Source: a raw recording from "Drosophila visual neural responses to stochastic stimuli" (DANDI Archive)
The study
The authors alter ion channel expression in single neuron types of the fruit fly motion-detection circuit and ask how the timing of excitatory and inhibitory inputs relates to the speed tuning of the direction-selective T4 and T5 cells. Tm3 neurons are excitatory medulla inputs to T4.

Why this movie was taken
It is one of many recordings of Tm3 in control and manipulated flies, not chosen for what it shows. This living female carries RNAi against the potassium channel slowpoke in Tm3. Tm3 neurons in the optic lobe express the voltage indicator ArcLight, which dims slightly on depolarisation; two-photon imaging, 930 nm excitation. There is one grayscale fluorescence panel. The clip is an excerpt (raw frames 6931-7710 of 10060), 4 raw frames averaged per frame, 195 frames over 59.69 s if the 13 Hz rate is right (a series header says 3 Hz). Frames appear already motion-corrected, which can leave black margins and jumps; they are lightly smoothed, with fixed contrast. Visual stimuli were used in the session, but their content and timing in this clip are not stored. Voltage signals may be too small to see; horizontal stripes or uniform flicker are probably stray stimulus light. Scale and orientation are unknown.

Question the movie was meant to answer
How does the membrane voltage of Tm3 neurons with slowpoke RNAi respond over time to visual stimuli, compared with control Tm3?

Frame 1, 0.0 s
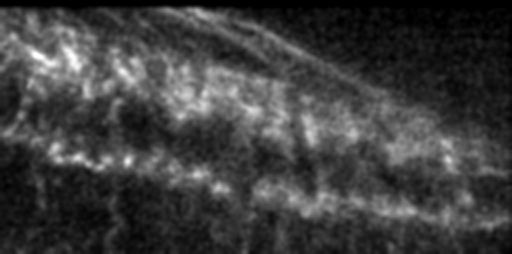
Tm3 neurons carry brightness-increment signals through the medulla to T4. In known anatomy, each Tm3 has its cell body at the outer medulla, arborises in the outer layers (about M1-M5), crosses to a second arbor in M9-M10, where it excites T4 dendrites, and sends an axon on to the lobula. Light reduces glutamatergic inhibition from L1, so Tm3 depolarises and releases acetylcholine. Slowpoke is a calcium-activated potassium channel that helps repolarise membranes, so its knockdown might slow or prolong Tm3 responses and shift when excitation reaches T4. That is the prediction to be tested.

Here ArcLight outlines the repeated Tm3 population: a broad, patchy band, probably the outer arbors, and a thinner beaded band, probably the M9-M10 arbors. A few thin neurites cross the dim layers between them, and others continue beyond the beaded band, probably toward the lobula. The oblique fibres above the broad band may be neurites leading to cell bodies.

The arbors look intact and layered. Bright spots mainly show where labelled membrane is dense or strongly expressing, so one frame cannot reveal voltage. Resting and stimulated states can only be separated by following the same arbor over time, looking for dimming on depolarisation.

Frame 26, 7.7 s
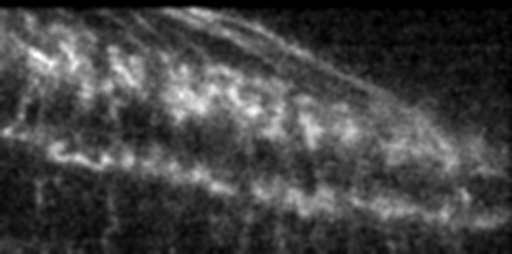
The Tm3 population brightens as a whole during this interval, the first change here that could be a voltage signal. Averaged over each layer, the outer and inner arbors stay level until about 4.3 s, then rise together by roughly 8-10% by 7.4 s, with the same branches in view. ArcLight brightens when cells repolarise or hyperpolarise, and the size is within its range (30-40% loss for a 100 mV depolarisation in cultured cells, PMC3842285), so many Tm3 cells may be becoming less depolarised together. A slow drift in depth or laser power could also do this, and the stimulus is not recorded, so nothing here yet shows whether slowpoke loss prolongs Tm3 depolarisation.

Which processes are in view also changes. Around 3.7 s, thin neurites spanning the gap between the broad and beaded bands become clearer, including one near the tapering end, then fade again. Neurites do not grow and retract that fast, so slight brain movement probably carried them through the optical plane. Their brief continuity supports the earlier reading that Tm3 cells link the two arbors, and means a single dimming arbor could simply have left focus.

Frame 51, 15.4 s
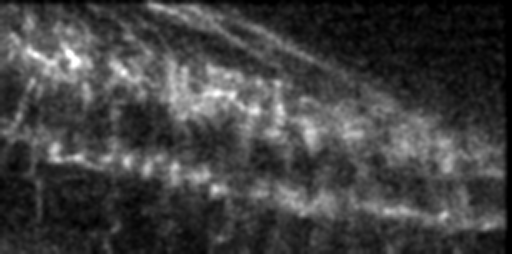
The Tm3 population's shared brightness crests near 9 s, then fades by about 6-8% in both layers over the next 4-5 s. The arbors keep nearly the same pattern throughout, so this slow fall is not branches leaving focus one by one. Dimming is the direction expected if many Tm3 cells depolarise together, but with no stimulus record a slow change in depth or illumination remains possible.

Between 15.1 and 15.4 s the brain moves, bringing a different set of Tm3 processes into the imaging plane as the blank upper margin disappears. In the inner, probable M9-M10 band, part of one winding process fades while nearby swellings stand out as separate beads, probably individual terminal branches or boutons. At the same time, thin vertical branches sharpen in the outer arbors, and a neurite below the inner band becomes a longer, straighter line. Depolarisation would dim ArcLight without redrawing the arbors, and remodelling would not happen across the whole tissue in a fraction of a second. The fly's own muscle activity may have shifted the brain. The effect of slowpoke knockdown is still unresolved, and brightness across this shift cannot be compared as voltage.

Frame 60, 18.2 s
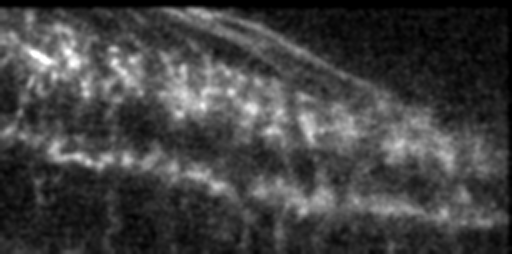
The Tm3 arbors complete a short excursion through depth in this interval, and no voltage response can be separated from it. The brain is furthest from its earlier position at 15.7-16.0 s, then comes back until by about 17.5 s nearly the same processes are in view as before 15.4 s. In the inner band, the separate beads seen at 15.4 s give way from about 16.6 s to a winding, continuous process, clear by 17.8-18.2 s, much like the one that faded before 15.4 s. This return supports reading those beads as parts of a branch cut by the imaging plane; no terminals were remodelled.

Other Tm3 processes change in different directions. The oblique fibres soften around 16.0 s, then become crisp by 18.2 s, while the long neurite below the inner band breaks into a shorter, fainter trace. Depolarisation would dim ArcLight along a process without changing which segments are visible. The returning blank upper margin also fits tissue moving back. Both layers are a few percent dimmer at 16 s and recover by 18.2 s, but the plane differs, so this cannot be read as voltage and slowpoke's effect on Tm3 timing remains unresolved.

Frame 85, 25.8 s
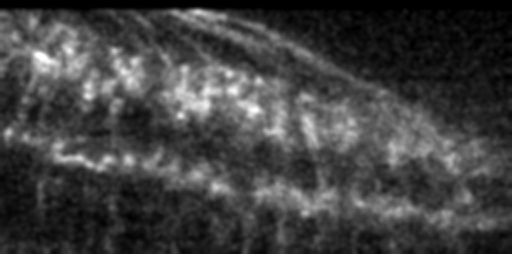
The Tm3 population goes through a second slow cycle of shared brightness. Both layers crest around 18.5-19.5 s, about 10 s after the crest near 9 s, sink by roughly 6-9% to 24 s, and recover most of it by 25.8 s. The winding process in the inner band, which returned by 18.2 s, stays recognisable throughout, so the brain keeps close to one depth apart from small rocking. A swing shared by both layers could be a population voltage response to a repeating stimulus, the low phase being the more depolarised one. The outer arbors do soften around 20.6-22.2 s and sharpen again by 25.8 s, so a small shift in depth may contribute.

The plane at 25.8 s shows more of how these cells are wired. Thin oblique fibres now reach the outer edge of the broad band, supporting the guess that they are neurites from cell bodies. Farther along, a fine process leaves an elongated outer patch and crosses toward the inner band, as expected of a Tm3 axon carrying signals to its M9-M10 terminals. This connectivity looks intact at this level, but says nothing about whether slowpoke knockdown alters response timing.

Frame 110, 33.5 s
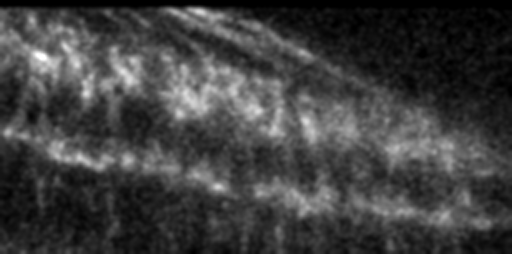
The Tm3 population brightens and fades again as a whole. Both layers crest at 28-29.5 s, a third crest about 10 s after the last, and fall by some 8-9% by 33 s. Small rocking continues on top: the winding inner process is crisp at 25.8 and 29.5 s, blurred at 28.3 and 31.1 s, sharp again at 32.3 s, and softer by 33.5 s. The brightness swing does not follow this sharpness, since the arbors are already bright at 28.3 s while blurred, and it falls while the same branches stay in view. Rocking alone therefore explains it poorly. A repeated, population-wide voltage change is a reasonable candidate, with the fading phase probably depolarisation, but slow illumination change cannot be excluded.

The fine process from the elongated outer patch nearly disappears at 31.1 s, reaches clearly toward the inner band at 32.3 s, then fades again. Its return along the same path strengthens the reading of a stable Tm3 axon linking the two arbors. Without stimulus times or a control in view, slowpoke's effect on Tm3 timing remains unresolved.

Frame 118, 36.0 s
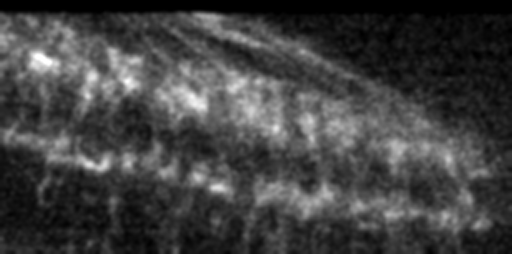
The Tm3 population dims briefly and together. At 34.5 s both layers are about 8-9% below their level at 33.5 s, and by 35.1 s they are back near it, with much the same branches in view. This falls about 10 s after the previous low near 24 s, so it fits the low phase of the slow cycle and could be a shared depolarisation. The arbors also soften at 33.8-34.5 s, however, so a momentary defocus may account for part of the dip. After a slightly different plane at 34.8 s, where the winding inner process runs into the next swelling, both layers brighten by a few percent more toward 36.0 s.

The brain then shifts further. At 35.7 s the fine process from the elongated outer patch reaches almost to the inner band, and by 36.0 s it is largely lost while a link near the tapering end becomes clearer. The blank upper margin widens too, so displacement explains this change of branches better than signalling. The recurring path again supports a stable Tm3 axon, but says nothing about how slowpoke knockdown affects timing.

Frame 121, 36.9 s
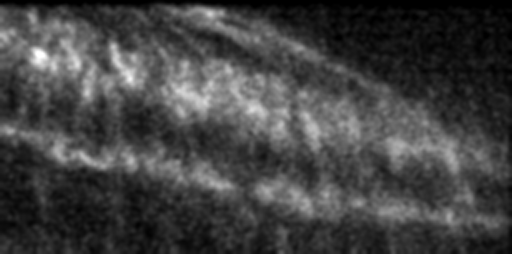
The Tm3 arbors are still being carried through the imaging plane, and no voltage response can be separated from that motion. Within about a second the inner, probable M9-M10 band goes from separate bright swellings to a smoother, more continuous strip. The winding process loses some peak brightness, as depolarised ArcLight would, but its bends also change and the gaps beside it fill in, so a new slice through the terminals explains this better. The neurites below the band, including a small hooked one, fade over the same interval, while in the outer arbors a compact patch resolves into a slender oblique branch by 36.9 s.

At 36.6 s a faint oblique process runs from an outer branch almost to the inner band, then is lost by 36.9 s. It is probably another Tm3 axon crossing between the arbors, briefly lying in the plane. The narrowing blank margin suggests the brain is moving partly back. Slowpoke's effect on timing remains unresolved.

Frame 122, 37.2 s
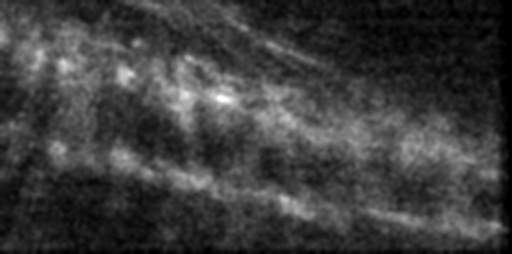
The Tm3 arbors have just been carried abruptly into a different imaging plane, in the largest displacement so far, within a single 0.3 s step. Both layers remain, but almost no individual branch can be matched: the oblique patches of the outer arbors give way to a thinner, more diffuse band with one intense, compact spot, and the inner, probable M9-M10 band loses its winding process for a few swellings joined by a narrow strip.

Much of the outer layer looks dimmer, as depolarised ArcLight would, but its branches are replaced too. The new spot is far too bright for a few-percent voltage signal, and is probably a dense branch or neurite entering focus. A faint column now spans the layers near the thicker end, perhaps Tm3 axons in a new slice. The shift of the blank margins shows that the partial return I suggested at 36.9 s did not hold; a sudden muscle contraction is a plausible cause. Voltage cannot be compared across this jump.

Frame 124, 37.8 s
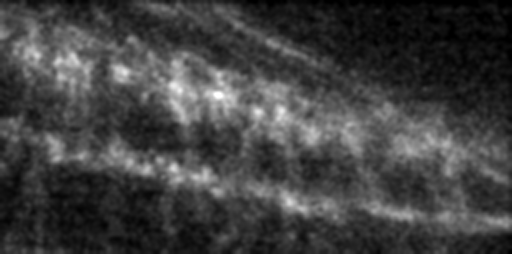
The Tm3 arbors stay near the depth they jumped to rather than returning at once. The intense compact spot and the swellings of the inner band can be followed from 37.2 to 37.8 s, while finer branches come and go around them. A looped outer branch beside the spot is clear at 37.5 s and largely lost by 37.8 s, when the outer arbors resolve into separate clumps and the inner, probable M9-M10 terminals look more finely beaded. Repolarising Tm3 cells would brighten ArcLight, but would not redraw these branches, so residual movement explains the recovery better. The diffuse outer layer at 37.2 s was therefore probably partly motion blur, not only a new plane.

This slice also shows several faint processes crossing the gap at intervals, including one near the tapering end at 37.5-37.8 s. They are probably Tm3 axons from different columns, linking outer arbors to the terminals that excite T4. Slowpoke's effect on timing remains unresolved.

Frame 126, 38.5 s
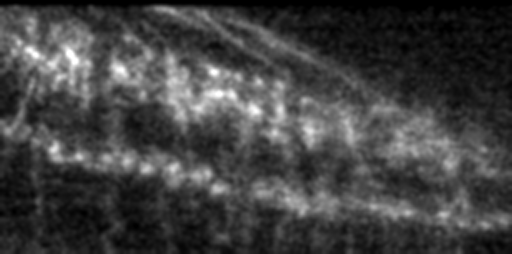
The Tm3 arbors are being carried back toward their earlier depth, and no voltage response can be separated from that movement. The view at 38.2-38.5 s closely matches the one passed through at 15.4-16.0 s, so the tissue is retracing a path it has taken before. By 38.5 s the inner, probable M9-M10 band has become a row of distinct swellings, the oblique fibres have separated into at least two thin strands, and the outer clumps show fine vertical branches. Repolarisation would brighten ArcLight but could not sharpen both layers and the fibres together, so a change of plane, with less motion blur, fits better. The intense compact spot, still there at 38.2 s, opens into a short lateral chain, supporting the idea that it was a dense branch.

A smooth process near the thicker end, absent at 38.2 s, again runs from the outer arbors to the inner band. The same link was in view at 0.0, 15.4 and 29.5 s, so it is probably one stable Tm3 axon that comes back whenever this depth does. The row of swellings probably represents terminals of several Tm3 cells. Slowpoke's effect on timing remains unresolved.

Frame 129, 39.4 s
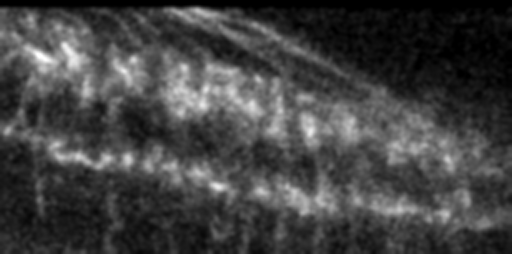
The Tm3 arbors are now sliding more gently through the imaging plane, and still no voltage response can be separated from that movement. In the outer arbors, the bright lateral chain persists through 39.1 s, then loses most of its contrast by 39.4 s. Local depolarisation would also dim ArcLight, but this fall looks too large for a few-percent signal and the chain's outline breaks up too, so it has probably left focus.

At the thicker end of the inner, probable M9-M10 band, swellings that were separate at 38.5 s are joined by a winding process from 38.8 s onward, much like the one lost in the jump. Some of those beads were therefore probably cuts through one branch, which weakens my suggestion that the row represents several cells' terminals.

The smooth crossing process fades gradually, while at 39.1 s another briefly links the layers near the tapering end, probably a second Tm3 axon. Slowpoke's effect on timing remains unresolved.

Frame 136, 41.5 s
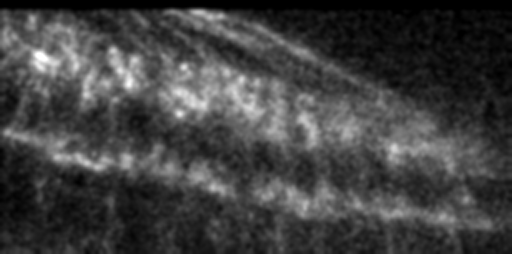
The Tm3 population rests near one depth for about 1.5 s, giving the best voltage comparison since the jump. From 39.4 to 40.9 s the paired bright patches in the outer arbors, the winding process in the inner, probable M9-M10 band and the process linking the layers at the thicker end all stay recognisable. The outer layer holds its brightness, while the inner layer loses about 5%. A depolarisation confined to the terminals is unlikely, because the slow swings before the jump were shared by both layers; a small slip in depth past the bright winding process fits better.

At 41.2-41.5 s the plane slips again. One of the paired patches loses its contrast, neighbouring outer branches sharpen, and the long neurite below the inner band shrinks to a faint remnant. The inner terminals, beaded at 39.4 s, merge into a smoother strip, most obviously toward both ends. Such opposite changes fit tissue movement better than signalling. The thicker-end link persists, though fainter, as expected of the stable Tm3 axon seen at 38.5 s. Slowpoke's effect on timing remains unresolved.

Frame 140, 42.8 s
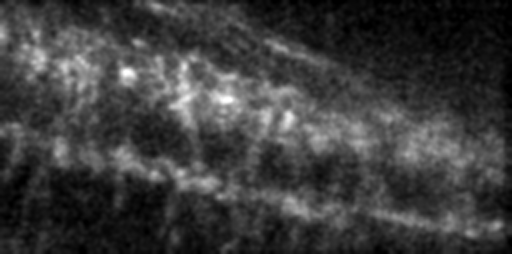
The Tm3 arbors repeat the abrupt excursion of 37.2 s. From 41.5 to 42.5 s the brightest outer patch at the thicker end and the winding process in the inner, probable M9-M10 band stay recognisable, while fine processes come and go around them: at 41.8 s a curved one reaches from the outer arbors toward the inner band, and several neurites below that band sharpen, then fade. The view around 42.2 s resembles the one at 36.0 s, so the tissue again drifts first to the side opposite the jump.

By 42.8 s, in one 0.3 s step, compact outer spots appear, the winding process is lost, and the inner band thins to a fine strand toward the tapering end. The blank upper margin disappears too. These are much the same branches that came into view at 37.5-38.2 s, so the brain has moved along the same path to nearly the same depth, perhaps driven by a repeated muscle contraction. The fall in brightness at this step cannot be read as depolarisation.

This plane catches a branched outer arbor continuing as a process to the inner band, with a fainter crossing beside it. These are probably neighbouring Tm3 axons. Slowpoke's effect on timing remains unresolved.

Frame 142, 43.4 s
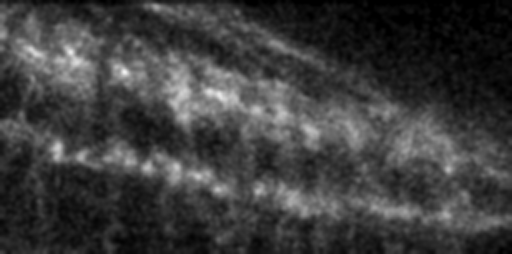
The Tm3 arbors hold near their displaced depth for about 0.3 s, then begin to return, and no voltage response can be separated from the movement. At 43.1 s the view closely matches 37.5 s: the compact outer spots and the two crossing processes remain recognisable, though the crossings are fading. By 43.4 s it matches 38.2-38.5 s instead, a point on the earlier return path. The brightest outer spot has become an oblique streak and both crossings are nearly lost, while the inner, probable M9-M10 band sharpens into a row of beads. Depolarisation could dim the outer spots, but would not reshape them or bring out the beads.

At 43.1 s the oblique fibres separate into several parallel strands, as expected if they are a bundle of neurites from different Tm3 cell bodies. At 43.4 s a dark cleft divides the outer arbors near the thicker end, where one also ran at 38.5 s, so it is probably a real structure at this depth, perhaps an unlabelled trachea or a gap between columns. A thin process beyond it links the layers, probably a Tm3 axon. Slowpoke's effect on timing remains unresolved.

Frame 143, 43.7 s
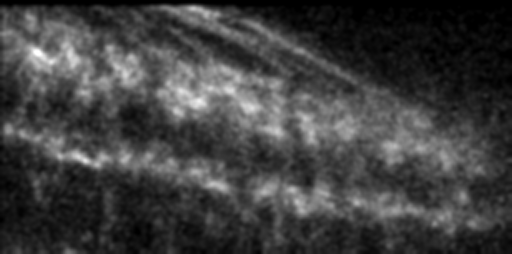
The Tm3 arbors arrive back near their usual depth within this 0.3 s step, so the second jump, like the first, is reversible. In the inner, probable M9-M10 band, the beads toward the thicker end give way to a short, bright continuous strand, part of the winding process seen before the jump, and a more diffuse strip. The outer streaks are replaced by broader clumps, while the oblique fibres sharpen into at least three strands. Both layers also recover brightness, but with different branches in view this is no measure of repolarisation; the returning blank upper margin fits displacement.

The separated strands strengthen the reading of a bundle of neurites from several Tm3 cell bodies. The dark cleft in the outer arbors has narrowed to a shallower gap at the same place, as expected if this plane only grazes the structure. A break in the inner band persists across the step, perhaps a space between neighbouring terminals. Faint processes below that band may be axons continuing toward the lobula. Slowpoke's effect on timing remains unresolved.

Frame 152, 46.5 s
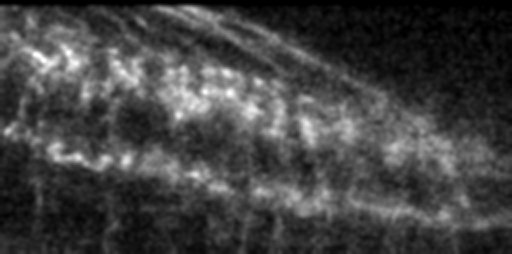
The Tm3 population brightens as a whole once the brain has settled. From 44.3 to 46.5 s the outer clumps, the winding process in the inner, probable M9-M10 band and the break in that band all stay recognisable, while both layers gain roughly 7-10%. With the same branches in view, this resembles the shared rise after 4.3 s and could be Tm3 cells repolarising together, but recovery from the jump, as the plane settles and blur clears, may contribute. The winding process, already back at 43.7 s, is now sharper, so the diffuse look then was probably partly motion blur.

This steadier plane also shows the wiring better. Near the thicker end, a slender process links the two layers throughout. Beside it, a fainter crossing roughly lines up with a neurite below the inner band, as expected if a Tm3 axon passes its M9-M10 terminals and continues toward the lobula, though two overlapping cells could look alike. Slowpoke's effect on timing remains unresolved.

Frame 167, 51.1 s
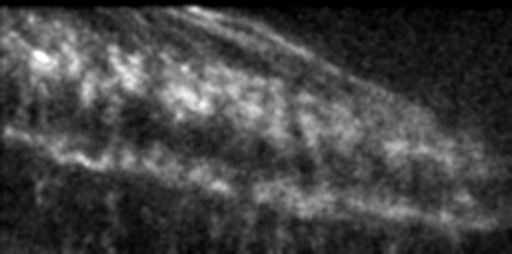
The Tm3 population reaches another shared brightness crest and fades again. Both layers peak around 47.5-49.3 s, about 20 s after the crest at 28-29.5 s, and are some 4-6% lower by 51 s. The winding inner process, the break in that band and the process linking the layers at the thicker end remain recognisable until about 50.5 s, so changing branches do not explain most of this. The spacing keeps to the 10 s cycle seen before the jumps, as a repeating stimulus would produce, and the falling phase is the direction of depolarisation. No stimulus time is stored to test that.

The steadiness is not perfect. At 48.0 s the winding process smooths and the outer branches soften, then both return by 48.6 s. At 51.1 s a similar but stronger change occurs: the linking process is largely lost and the inner band smooths, while one outer patch at the thicker end becomes more compact and brighter. Opposite, shape-changing effects suggest the brain is again rocking through focus, on top of the slower swing. Slowpoke's effect on timing remains unresolved.

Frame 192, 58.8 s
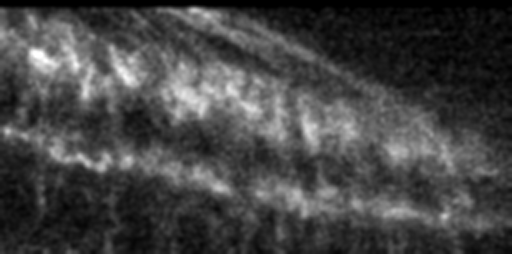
The Tm3 population goes through one more slow cycle while keeping the same arbors in view for nearly 8 s. Both layers sink to a low near 54 s and climb by about 5-8% to a crest by 58-58.8 s, roughly 10 s after the last. The brightest outer patch, the winding inner process and the break in the inner band persist throughout, so this shared swing is not explained by changing branches and is a candidate for a repeated Tm3 voltage response.

Smaller rocking goes on independently. The linking process lost at 51.1 s is back by 52.3 s, weaker at 53.5 s, clearest at 56.3 s and nearly gone by 58.8 s. When it is clear, the winding process ends in a hook; when it fades, a sloping strip appears there instead. At 58.8 s nearby outer branches sharpen as the link disappears, which depolarisation would not explain.

When visible, the link runs beaded from beneath the bright outer patch to a bright inner swelling, probably a stable Tm3 axon reaching its M9-M10 terminal. At 54.8 s a second strand diverges beside it, either a branch or another cell's axon. Slowpoke's effect on timing remains unresolved: it needs stimulus-aligned averaging and control flies.

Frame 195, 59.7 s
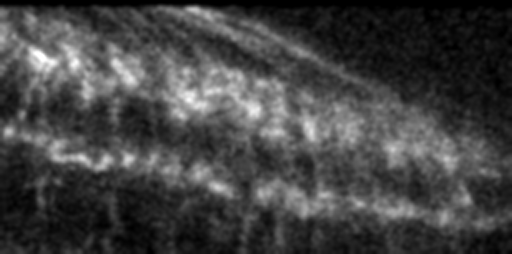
The Tm3 population ends the clip near a crest of its shared brightness: both layers stay within a few percent of their level at 58.8 s. The bright outer patches, the winding inner process and the break in the inner band all persist.

The Tm3 processes crossing between the layers keep shifting in and out of focus. At 59.1 s the link at the thicker end returns as the winding process regains its hook, as before. By 59.7 s, though, fine strands still run beneath the bright outer patch while the hook has flattened, so the rocking passes through more than two depths. Also by 59.7 s, a short beaded process below the neighbouring outer patch sharpens, roughly in line with a neurite beyond the inner band. It is probably a Tm3 axon continuing toward the lobula, although its middle stretch is too faint to trace.

The layered wiring appears intact, and the arbors brighten and fade about every 10 s, but this clip alone cannot show whether that cycle is driven by the stimulus or whether slowpoke knockdown changes Tm3 timing.

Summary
Tm3 neurons carry brightness-increment signals from the outer medulla to M9-M10, where they excite T4. Light should depolarise them and dim ArcLight. Slowpoke normally helps repolarise membranes, so its knockdown might prolong responses. ArcLight outlined probable outer arbors, M9-M10 terminals, crossing axons and oblique neurites.

Both Tm3 layers slowly brightened and faded together about every 10 s, by roughly 7-8% from low to high. Crests came near 9, 19, 28.5, 48.5 and 58.5 s and lows near 24, 34.5 and 54 s, where the view was steady enough to compare. This is hard to see by eye but clear when each layer is averaged. It barely followed focus or position, and the dark background did not share it, so a population voltage response to a repeating stimulus is a good candidate.

Movement was the most obvious change. For most of the clip the tissue rocked slightly around one depth. A short excursion at 15.4-17.5 s was followed by abrupt jumps at 37.2 and 42.8 s. All three followed one path: the second jump brought back much the same branches as the first, and each time the arbors returned without lasting remodelling. One axon at the thicker end reappeared from 0.0 to 59.7 s whenever its depth was in view.

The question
This movie answers the question only in part. It shows a rhythm that could be Tm3 voltage, with fading as the depolarising phase, but stimulus timing is missing and slow changes in illumination or depth are not fully excluded. A control recording from the same dataset supports the stimulus reading: its Tm3 arbors dim by about 4-8% within roughly half a second every 10 s, then largely recover over a few seconds. A second slowpoke-RNAi fly shows a weaker 10 s rhythm; in a third it was not clear above noise. In this fly the fall looks more gradual than in the control, as slowed responses might look, but one fly of each kind, with movement and unknown stimuli, cannot show that slowpoke is the cause. Jumps such as those at 37.2 and 42.8 s cannot be read as voltage. Stimulus-aligned traces from stable arbors, in several flies of both genotypes, are needed.

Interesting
1. The 10 s cycle appears in both layers at once, so it probably involves most of the Tm3 cells in view. I am confident of the rhythm, moderately so that it is voltage. Recording stimulus times, and a voltage-insensitive fluorophore in the same cells, would test this.

2. The brain makes the same excursion at 15.4, 37.2 and 42.8 s, and both large jumps follow about a second of drift the other way. These jumps are 5.6 s apart and do not keep to the 10 s cycle. A stereotyped muscle action is a guess; filming the fly alongside a structural second-channel marker would separate behaviour, motion and voltage.

3. Two gaps in the arbors keep their places all through the clip. The break in the inner band is clearest at the usual depth. The cleft in the outer arbors is deepest at 15.7 and 38.5 s and still present, though shallower, at 0.0 and 59.7 s. They may be weakly labelled columns, tracheae or unlabelled neurites. I am confident they are real, but not of their cause; volumetric imaging with column, tracheal or glial markers would identify them.

